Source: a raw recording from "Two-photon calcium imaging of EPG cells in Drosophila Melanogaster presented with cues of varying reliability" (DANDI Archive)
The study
The authors image EPG (head-direction, or compass) neurons in head-fixed flies walking on an air-supported ball, with a visual stripe and/or wind as direction cues, to ask how cue reliability shapes the head-direction signal and how cues are combined and learned.

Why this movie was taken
One recording of many across flies and cue blocks. Adult female Drosophila (fly 31, 60D05/GCaMP7f); a bright stripe is the only cue, in closed loop (it moves with the fly's own turns), after a block pairing stripe and wind. EPG axons tile the protocerebral bridge, which runs across the frame; each half maps the full circle of directions. GCaMP7f brightens with calcium. Top: fluorescence, mean of 12 planes. Bottom: rise above each pixel's 20th percentile in this clip; leftover brain movement also shows. 183 frames, 0-59.47 s, about 0.33 s apart, 3 volumes averaged per frame; rotated 90 degrees, possibly mirrored, motion-corrected, smoothed, fixed contrast. Depth and faster changes are lost; no scale. The clip had the most turning of three random stretches. Ball heading (cumulative degrees): 0 s 0; 7.5 s -190; 15 s -353; 22.5 s -432; 30 s -626; 37.5 s -758; 45 s -1047; 52.5 s -1237; 58.5 s -1337.

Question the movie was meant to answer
Where along the bridge is EPG calcium raised over time, and how, if at all, does this relate to the fly's heading?

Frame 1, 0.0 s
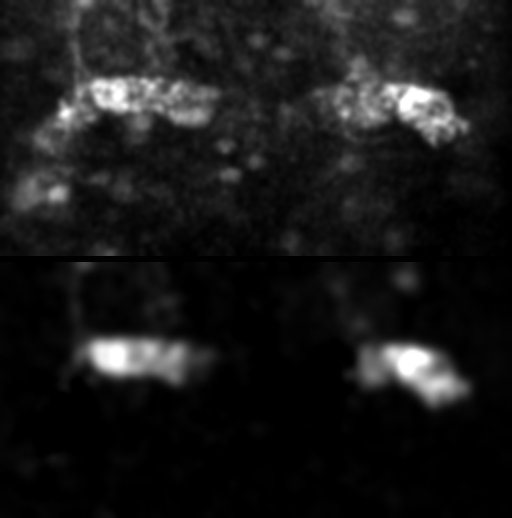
The fly's compass is holding one direction as two matching zones of raised EPG calcium, one in each half of the protocerebral bridge. Each EPG neuron has its dendrites in one wedge of the ring-shaped ellipsoid body and sends an axon to one bridge glomerulus, so a single bump on the ring appears twice here.

From other work, recurrent excitation and broad inhibition, partly through Δ7 neurons in the bridge, keep one bump alive. PEN neurons shift it when the fly turns, and plastic inhibitory inputs from visual ring neurons anchor it to the stripe. The offset between bump and heading differs between flies, so this frame alone cannot be read as a compass bearing.

GCaMP7f rises most in the middle-to-lateral part of both halves. Both zones have a weaker shoulder on the same side, toward the midline in one half and toward the outer tip in the other, as expected if the halves repeat the map in the same order rather than mirroring it. The far outer tip of the first half is visible in raw fluorescence but shows little rise, so it is mostly baseline.

The ball will turn about 3.7 times in one direction. A faithful compass should move both zones together, wrapping round about as often.

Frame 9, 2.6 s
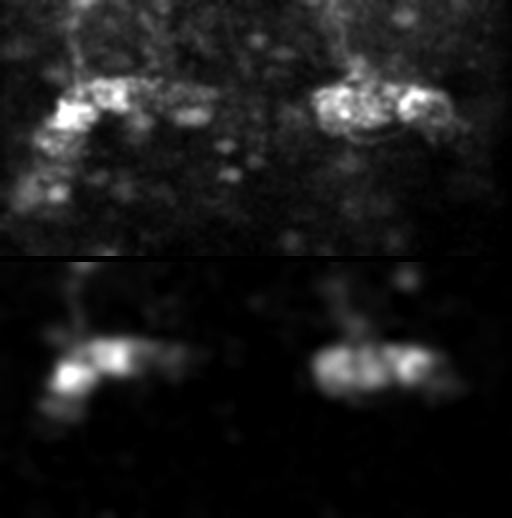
The compass is updating: the EPG bump has moved along the bridge, and both copies went the same way round the map. In the first half, calcium rises in the next glomerulus outward, which becomes as bright as the old peak, while the glomeruli nearer the midline fade. In the other half, the glomeruli nearest the midline fill in as the outer tip dims. Outward on one side and inward on the other is what a repeated, unmirrored map predicts, and whole-brain movement would not redistribute activity this way.

The shift starts slowly and happens mostly after 1.6 s. The old peaks stay bright beside the new ones, probably because the bump spans several glomeruli and GCaMP7f decays slowly.

The ball had turned -40 degrees by 1.5 s and -50 by 3 s, so a move of roughly one glomerulus (about 45 degrees) fits the size of the turn. The timing fits less well, since most of the turn came before 1.5 s and most of the shift after it, and one step cannot show which way round the map negative turning leads. Turn-driven PEN input probably pushes the bump, with the moving stripe also pulling it; this closed-loop movie cannot separate them.

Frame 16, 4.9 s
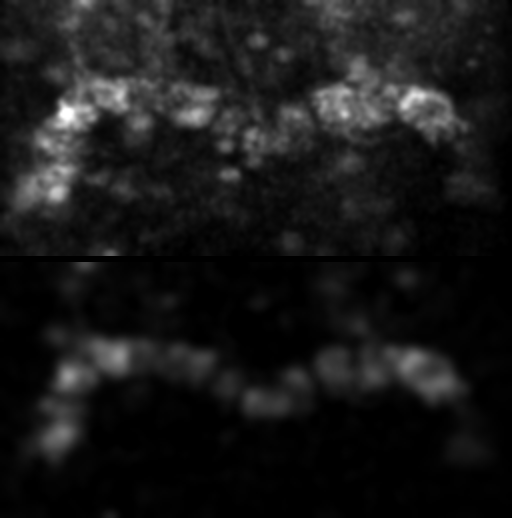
The compass first steps back, then loses its sharp bump. After 2.9 s EPG calcium returns toward the midline in the first half and toward the outer tip in the second, so both copies reverse together. By 3.9 s the bump is compact and strong, with the previous shift largely undone.

Calcium then spreads from both edges of the bump. By 4.2 s it refills the outer first half and the midline side of the second, and within one more frame the first half's midline glomeruli and the second half's outer tip light too. By 4.9 s the old peaks have dimmed but persist, leaving weak activity along nearly the whole bridge.

The outer side of the first half fills a little earlier and more strongly, but both edges widen within about 0.3 s, so no direction of travel can be read. Either inhibition is momentarily failing to confine one bump, or a fast sweep is blurred by frame averaging and slow GCaMP7f decay. The ball's recorded heading only ever goes one way (-50 degrees at 3 s, -114 at 4.5 s), so at least one of the two opposite steps before the spread did not follow a net turn. The compass and the turning fly are out of register as the bump broadens. If it was a sweep, a compact bump should soon re-form further round.

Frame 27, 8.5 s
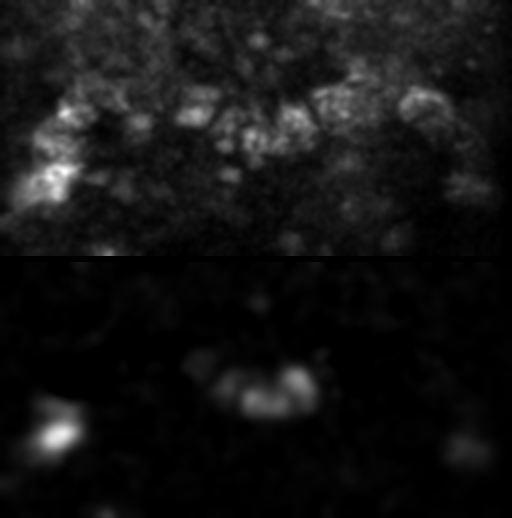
The compass re-forms a compact bump at a new direction, so the loss of confinement was temporary. EPG calcium stays spread through 5.6 s, then by 6.2 s concentrates at the first half's outer tip and in the second half's midline glomeruli, while the old peaks fade. The spread lasted over a second, so a brief real broadening or a jump remains as possible as a blurred sweep.

The bump then straddles the seam of the map. By 7.2 s the first half's midline glomeruli and the second half's outer tip join in, as a wrap predicts: activity leaving one end of each half reappears at the other. By 7.8 s these recede while the first tip and second medial glomeruli strengthen, a small step back; the tip stays brightest at 8.5 s.

The bump's net shift is roughly three to four glomeruli (135-180 degrees), and it settles as the ball reaches -177 degrees at 6 s and -190 at 7.5 s, so the size matches. The direction does not follow from this: near half a circle, -190 degrees ends almost where +170 would, and the spread hides the route. Negative turning could drive activity outward or inward in the first half, and only a visible path can decide.

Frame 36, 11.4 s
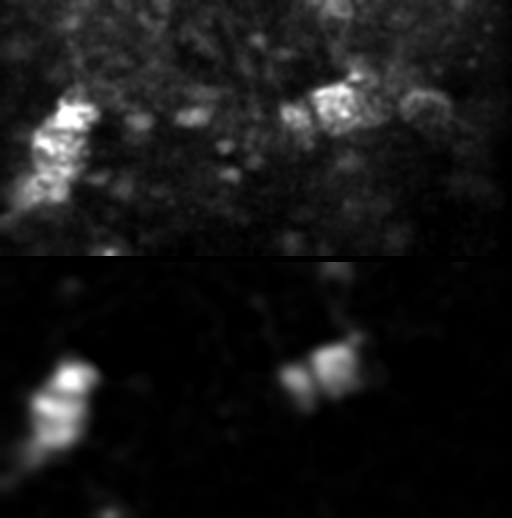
The compass holds its direction, then steps inward in the first half. Through 9.8 s the EPG bump stays at the first half's outer tip and the second half's medial glomeruli. Activity across the seam fades, leaving a narrower bump, as expected if inhibition confines it.

Between 9.8 and 11.1 s, both copies move together. Calcium spreads inward from the first half's tip to a third glomerulus, faint at 10.5 s and brightest by 11.4 s. In the second half, the midline glomeruli go dark and the next ones outward fill. The peak shifts one to two glomeruli without losing its compact shape, a smooth shift rather than a jump.

The ball keeps turning the same way throughout, from -219 degrees at 9 s to -268 at 10.5 s and -302 at 12 s. This is therefore not a turn back: it is the first clearly visible path during a steady turn, and it suggests that negative turning drives activity inward in the first half and outward in the second. The size fits too, since the ball turns about -50 to -60 degrees during the step.

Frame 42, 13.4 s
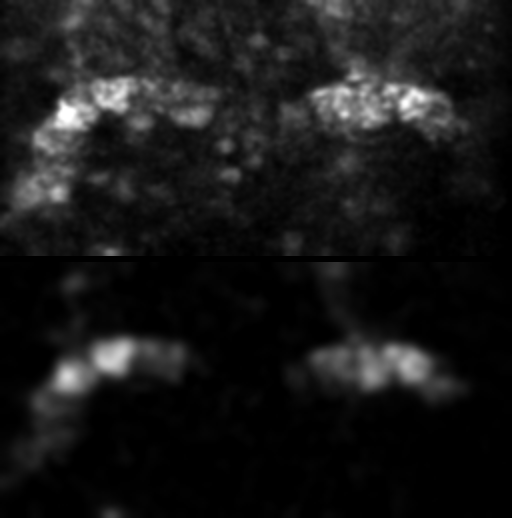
The compass keeps turning the way it began at 9.8 s, and the EPG bump now heads toward its starting direction. It first hesitates: at 11.8-12.1 s the second half's midline glomeruli weakly refill, then fade again. From 12.4 s, calcium rises in the next glomerulus inward in the first half and spreads outward in the second. The handover is gradual until 13.1 s, then fast: by 13.4 s the new glomerulus is the brightest, its inner neighbours are filling, and the first half's outer tip has dimmed sharply.

This is probably a turn-driven push, with new glomeruli recruited while inhibition silences those behind. That fast dimming suggests slow GCaMP7f decay alone does not explain the spread lasting over a second around 5 s.

The ball goes on turning negatively, from -302 degrees at 12 s to -326 at 13.5 s, so the steady inward path again fits negative turning driving activity inward. The bump moves more than one glomerulus while the ball turns about -30 degrees, so it does not copy the turn degree for degree and may be catching up or pulled by the stripe. On this sign, it should be near its starting place at 15 s (-353).

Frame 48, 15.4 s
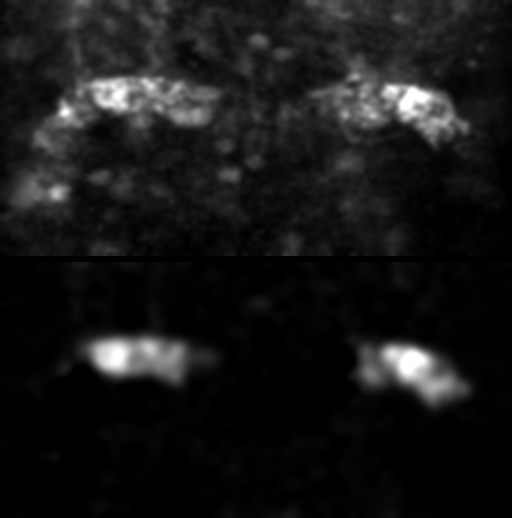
The compass completes its return and sharpens: by 15.4 s the EPG bump sits almost where it was at 0 s. It first slips back at 13.7 s, when the first half's outer glomeruli and the second half's midline ones brighten together. This briefly undoes the step I called fast at 13.4 s. From 14.1 s both copies resume their course, and by 14.7 s weak calcium nears the midline in the first half. The trailing glomeruli then go dark by 15.0 s while the peaks intensify, probably as inhibition confines the bump and recurrent excitation strengthens it. Raw fluorescence persists in the silenced glomeruli, so they have not left view.

The position matches my prediction, with the ball at -353 degrees at 15 s. From 9.8 s the bump has travelled inward over about half the map while the ball turned roughly -110 degrees, in the direction expected but further than the turn. The other half of the lap fell in the spread near 5 s, where no route is visible. A bump that ends on the right bearing although its steps do not match the turn in size is what anchoring to the stripe would give, more than turn integration alone.

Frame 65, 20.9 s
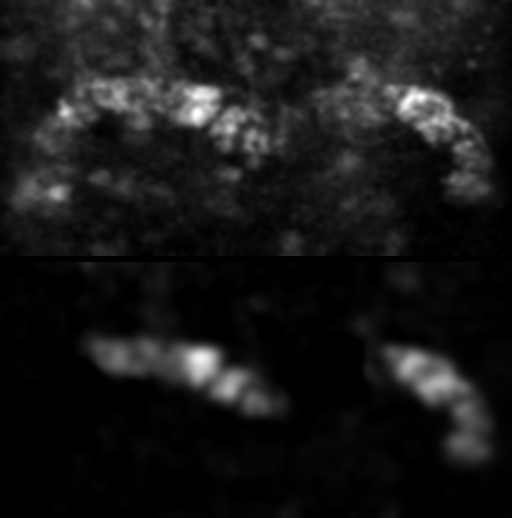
The compass holds its bearing for about four seconds, then moves quickly into a new part of the map. Around 16.7 s EPG calcium spreads one glomerulus outward in the first half and toward the midline in the second, and both copies are back by about 18 s. The ball turns out and back at the same time, from -353 degrees at 15 s to -329 at 16.5 s and -345 at 18 s, so positive turning pushed the bump outward, as the negative-inward sign requires.

At 19.9 s the first half's next inner glomeruli begin to fill. By 20.9 s activity reaches its midline glomeruli and the second half's outer tip, while the old peaks dim and the second half's medial side goes dark. The brightest zone in the first half moves two to three glomeruli. The lingering old peaks suggest frame averaging or slow GCaMP7f decay during a fast shift.

The direction fits the turn, but the ball goes only from -365 degrees at 19.5 s to -403 at 21 s, under one glomerulus. The compass has therefore run ahead of the fly by more than a glomerulus, as a bump pushed too hard by a fast turn might.

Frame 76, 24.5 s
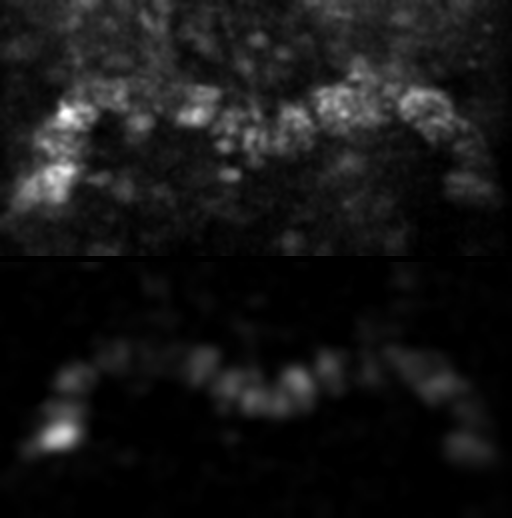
The compass stalls in a dim, spread state, then carries the EPG bump across the seam of the map. By 21.6 s calcium falls along the active zones while the first half's outer tip lights weakly. Until 23.9 s the pattern mostly wavers, with the inner peak briefly recovering at 22.9 s. By 24.5 s the second half's midline glomeruli fill and the first tip becomes brightest, while the old peaks fade but persist. Scaled to their own range, the two copies stay in step throughout.

The stall fits the fly's turning. The bump had run ahead of the ball, which turned only -29 degrees between 21 and 22.5 s; it wrapped after the ball resumed, with -87 degrees between 22.5 and 24 s. Activity reached the first half's midline before its outer tip took over, as expected when an inward-moving bump wraps. With the inward path seen since 9.8 s, this completes one visible lap in the same direction as the ball.

The dimming may reflect weaker drive or looser inhibition; a fast sweep blurred by averaging explains the final second better than the two-second stall.

The new peak lies near its place at -190 degrees. If tracking holds, it should lie about two glomeruli further inward by 30 s (-626).

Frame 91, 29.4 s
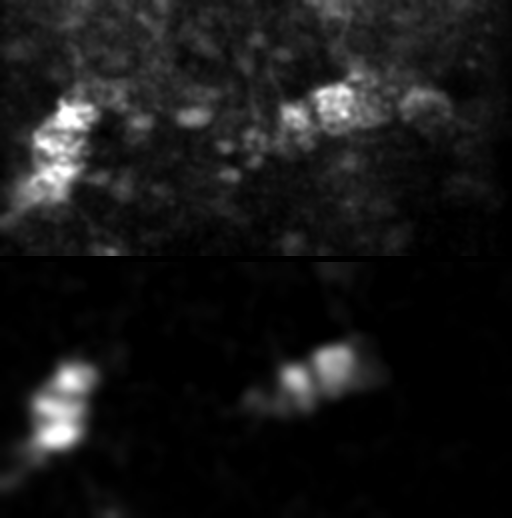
The compass recovers a confident bearing: the EPG bump sharpens, then edges inward in the first half along the direction linked to negative turning. By 26.1 s the leftover calcium along the bridge is gone, leaving the first half's outer tip and its neighbour active with the second half's medial glomeruli. Inhibition has probably regained control, so the earlier dim spread was temporary, whether a blurred sweep or a real loosening.

At 27.1 s, for a single frame, calcium drops and spreads inward to the fourth glomerulus and laterally in the second half; by 27.4 s three outer glomeruli are strong again, and by 28.4 s both copies have retreated to the seam. They advance again by 29.4 s, when the first half has three strongly active glomeruli. The ball does the same: it reaches -629 degrees at 27 s, turns back to -606 at 28.5 s and returns to -626 at 30 s. The bump therefore follows a turn out and back in both directions.

By 29.4 s the bump covers the glomeruli it held when the ball stood at -268 to -302 degrees, one lap earlier, close to where -626 should place it. The tip stays bright, so the bump has widened as well as shifted, but the compass is now close to register with the fly.

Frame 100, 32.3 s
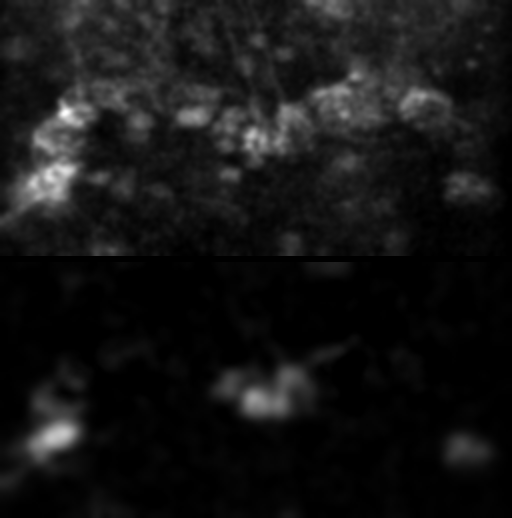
The compass drifts off the fly's heading: after holding until 30.7 s, the EPG bump moves back toward the seam of the map and partly across it. By 31.4 s calcium falls in the first half's inner active glomeruli while its outer tip stays bright, and the second half's midline glomeruli fill as the next ones outward dim. Both copies slip back slightly at 32.0 s, then move on quickly: by 32.3 s the first tip is dimmer, and its midline glomeruli and the second half's outer tip light, as a wrap predicts.

Peak calcium drops as activity spreads, probably because a fast shift is averaged within frames or recurrent drive weakens.

This runs against the inward direction tied to negative turning, and the recorded heading shows no turn back: the ball goes from -626 degrees at 30 s to -640 at 31.5 s. The bump is already about one glomerulus outward of its expected place at 31.5 s and moves further off by 32.3 s. A turn too brief for the heading samples is possible, but the compass is more likely to have slipped. If the stripe still anchors it, something should soon pull the bump back to the middle-to-lateral zone.

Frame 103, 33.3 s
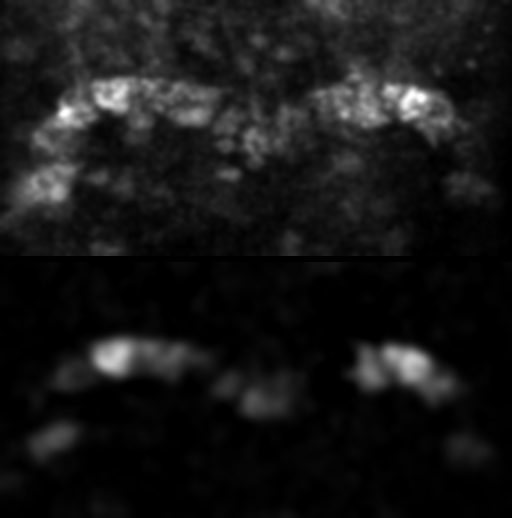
The compass relocates the EPG bump across the map, more like a jump than a smooth sweep. At 32.7 s weak calcium appears together in the middle-to-lateral glomeruli of both halves, while the old zones at the first tip and the midline glomeruli remain bright. By 33.0 s the two sets coexist, and by 33.3 s the new one dominates while the old fades. The second glomerulus from the first tip dims instead of filling, and the second half shows a dark gap between old and new zones.

The ball cannot account for it: it turns about -55 degrees between 31.5 and 33 s (-695), not half a circle. The new site is near the bump's starting zone, where -695 degrees should place it, so the move brings a compass that had slipped far off back close to the fly's heading.

From other work, a ring attractor can shift to a distant site when a new input outcompetes the old bump through mutual inhibition; in a model of the fly circuit, near-uniform inhibition gives such jumps, in which the neurons between are never fully active (PMC7419142). Strong stripe drive could do that here. A very fast turn between heading samples, blurred by averaging and slow GCaMP7f decay, is less likely but not excluded.

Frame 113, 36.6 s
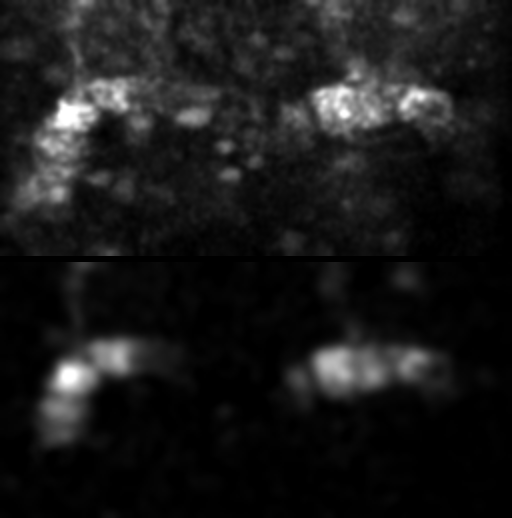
The compass settles on the relocated bearing for over two seconds, then shifts quickly again. By 34.0 s EPG calcium has left the first half's outer tip and nearly left the midline glomeruli, where a faint remnant is gone by 35.0 s. One compact bump remains in the middle-to-lateral zones of both halves, as expected if inhibition suppresses the losing site. Small spreads to either side until 35.9 s do not move its peak.

Between 35.9 and 36.6 s the first half's next outer glomerulus becomes brightest and those beyond it fill, while the inner ones go nearly dark. The second copy extends toward the midline as its lateral side dims. This matched shift of one to two glomeruli, with the old peak still active, looks like a push to neighbours, probably turn-driven, rather than a jump.

It runs outward, against the sign I favour for negative turning. With that sign, -758 degrees at 37.5 s should place the bump about one glomerulus inward of its 0 s position. Unless it returns quickly, the tracking is imperfect or the sign is wrong.

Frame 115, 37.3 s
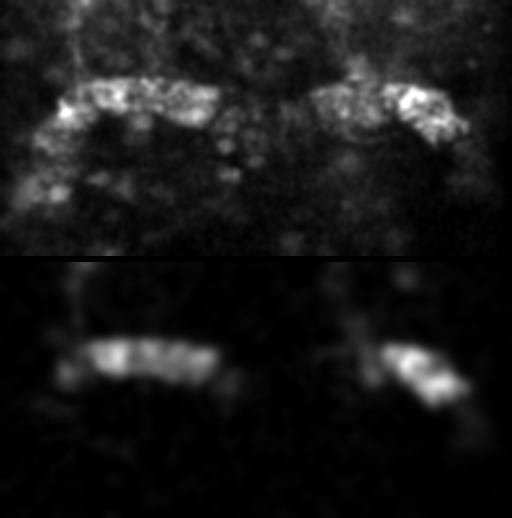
The compass reverses the outward step and swings the EPG bump rapidly inward, to about where heading predicts. At 36.9 s both copies only begin to shift, as the second half's outer glomeruli brighten and its medial ones dim slightly. By 37.3 s calcium fills the first half from its middle-lateral zone to the midline, while the outer glomeruli fade. The second copy is now compact on its lateral side, and its medial glomeruli have lost nearly all their rise.

That loss within one frame suggests inhibition silenced the trailing neurons, and that slow GCaMP7f decay alone cannot explain the longer blurs near 5 and 22 s. The first copy is broader and more even than the second, perhaps from averaging during the move or unequal glomerular responses.

The bump's centre lies one to two glomeruli inward of its 0 s place, close to the one predicted for -758 degrees at 37.5 s. The 36.6 s step was therefore brief, and my doubt about the sign weakens, although this match does not establish the route.

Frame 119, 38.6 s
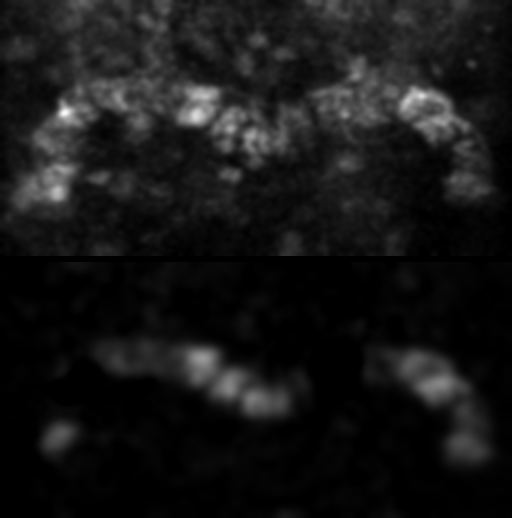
The compass is sweeping the EPG bump inward, glomerulus by glomerulus, toward the seam of the map, as a turn-driven push should. In the first half the activity peak settles on the glomerulus just lateral to the midline group by 37.6 s, then those closer to the midline fill in order, while the lateral ones fade over about a second. The second copy follows outward, reaching its tip. From 37.9 s the first half's own tip lights weakly and strengthens, as expected when the leading edge wraps.

No distant site wins suddenly, unlike at 33 s. The peak dims as it moves, probably through frame averaging or weaker recurrent drive, and the gradual trailing fade leaves room for GCaMP7f decay to widen a moving bump.

The ball turns -289 degrees from 37.5 to 45 s, so this visible sweep strengthens negative-turning-inward. If so, the bump should cross the seam and end about one glomerulus outward of its 0 s place by 45 s (-1047).

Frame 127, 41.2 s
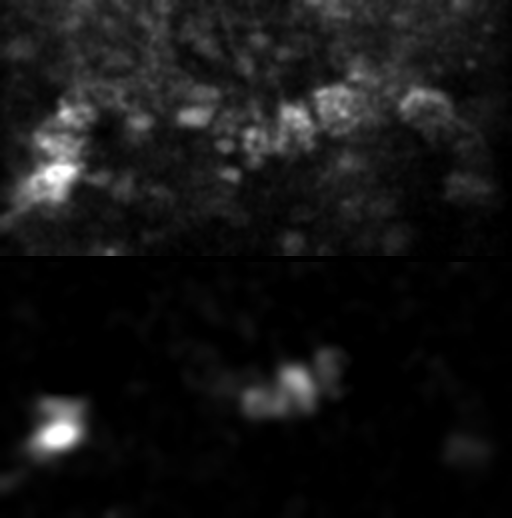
The compass carries the EPG bump onto the seam of its map and tightens it there, but only after a false start. At 38.9 s calcium fills the first half's outermost three glomeruli and the second half's medial ones. By 39.5 s this lead has shrunk back to the first tip, while the trailing glomeruli in both halves brighten slightly. Slow GCaMP7f decay cannot explain that recovery, so those neurons were probably driven again. The ball shows no turn back, going from -838 degrees at 39 s to -913 at 40.5 s; at 39 s the bump was ahead of it by more than a glomerulus, so competition between the overshooting edge and the stripe-matched position is the better explanation.

From 40.2 s the first tip and the second half's medial glomeruli strengthen as the trailing zones fade together. By 41.2 s these zones are almost silent, probably because inhibition confines the bump. The first tip looks far brighter than its partner, but mostly because its resting fluorescence is higher: relative to baseline, it rises 2.3-fold and the partner 1.9-fold, so the copies match in position and nearly in strength.

This supports the predicted inward wrap. The bump sits near its -190 degree place, where -913 degrees also points, so the compass is back in register with the fly.

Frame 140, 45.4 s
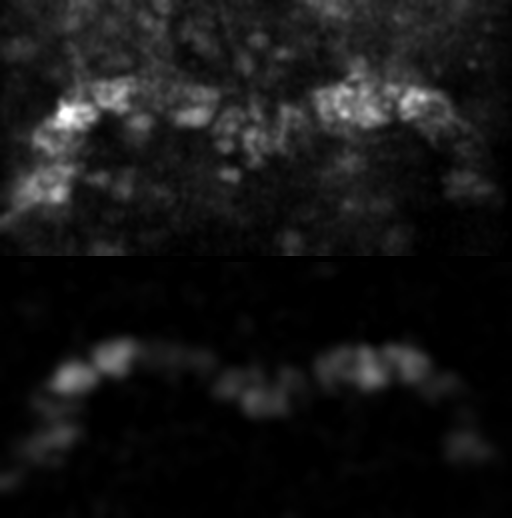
The compass holds its bearing at the seam, falls behind the turning fly, then loosens and catches up inward. Until 43.1 s calcium stays at the first half's outer tip and the second half's medial glomeruli, apart from a brief spread across the seam at 42.5 s. By 44.1 s the tip dims as the first half's midline glomeruli and the second half's outer tip brighten, a spread to the trailing side. The fly did not turn back: the ball goes steadily from -945 degrees at 42 s to -976 at 43.5 s and -1047 at 45 s. At 45 s most activity was still around the seam, two to three glomeruli behind.

The third glomerulus from the first tip lights weakly at 44.8 s. By 45.4 s it and the fourth lead, with the second copy shifted laterally to match, while the tip and its neighbour have dimmed and the midline glomeruli stay partly active. The neighbouring glomerulus lighting first fits a turn-driven push, but two sites coexist, so an old bump losing to a stripe-driven one is as likely.

The new centre lies up to about one glomerulus outward of its 0 s place, where -1047 degrees should put it. With the sweep seen from 37.6 s, this closes another lap in the inward direction, but by a late correction rather than steady tracking.

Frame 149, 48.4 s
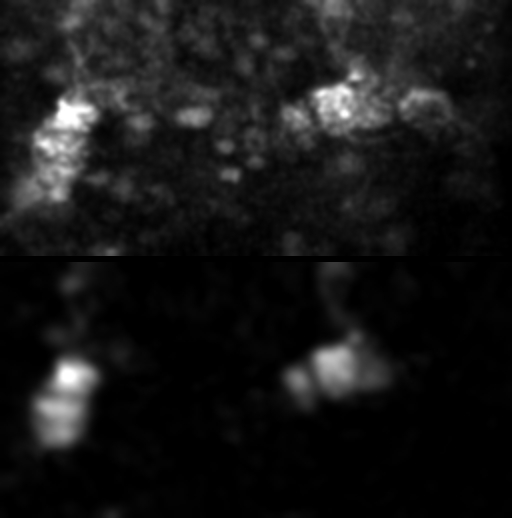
The compass settles near its 0 s bearing, then reverses with the fly. By 46.4 s EPG calcium has drained from the midline and the first half's outer tip, leaving a strong, compact bump in the middle-to-lateral zone of both halves. Inhibition has probably silenced the lingering seam activity.

By 47.1 s both copies move the other way. In the first half the third glomerulus from the tip becomes brightest, its outer neighbours fill, and the inner ones fade gradually until 48.4 s. The second copy moves medially to match. This ordered shift of about two glomeruli, through adjacent neurons, looks like a turn-driven push. Thin processes leaving the active glomeruli also brighten, probably neurites of the same strongly active EPG cells.

The ball does turn back, from -1068 degrees at 46.5 s to -1048 at 48 s, and positive turning pushing the bump outward is what the negative-inward sign requires. The shift is larger than those 20 degrees, but the bump stays within about one glomerulus of its expected place at both times. Heading at 52.5 s (-1237) predicts a bump near the seam, which either direction could reach, so only the route will be informative.

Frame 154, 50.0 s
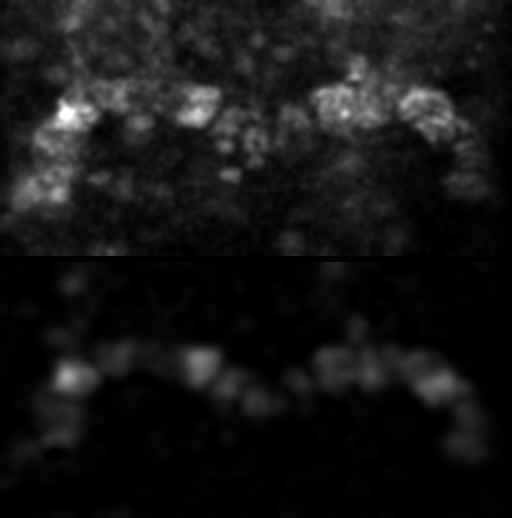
The compass abandons its outward step and raises a second EPG site further inward, passing through a dim, spread state. The outward push lasts only until 48.7 s, when the first half's tip brightens and the second half's midline glomeruli light weakly. By 49.0 s the glomerulus just inward of the peak has partly filled, and the second copy extends laterally to match. From 49.3 s the tip and its neighbour fade quickly, while calcium rises near the first half's midline and in the second half's outer glomeruli; by 50.0 s these form new peaks about three glomeruli on.

The glomeruli between do not pass the peak along: the fourth from the tip fades again as the new site grows, and the third remains active. That looks less like a sweep than like an old bump competing with a new one under loosened inhibition, although averaging within frames could hide a very fast move.

The ball has resumed negative turning, from -1048 degrees at 48 s to -1101 at 49.5 s. The new site lies about where heading should place the bump at 50.0 s, and the persistent one about where it stood two seconds before. If the new site wins, the bump should wrap to the first tip shortly after 52.5 s (-1237).

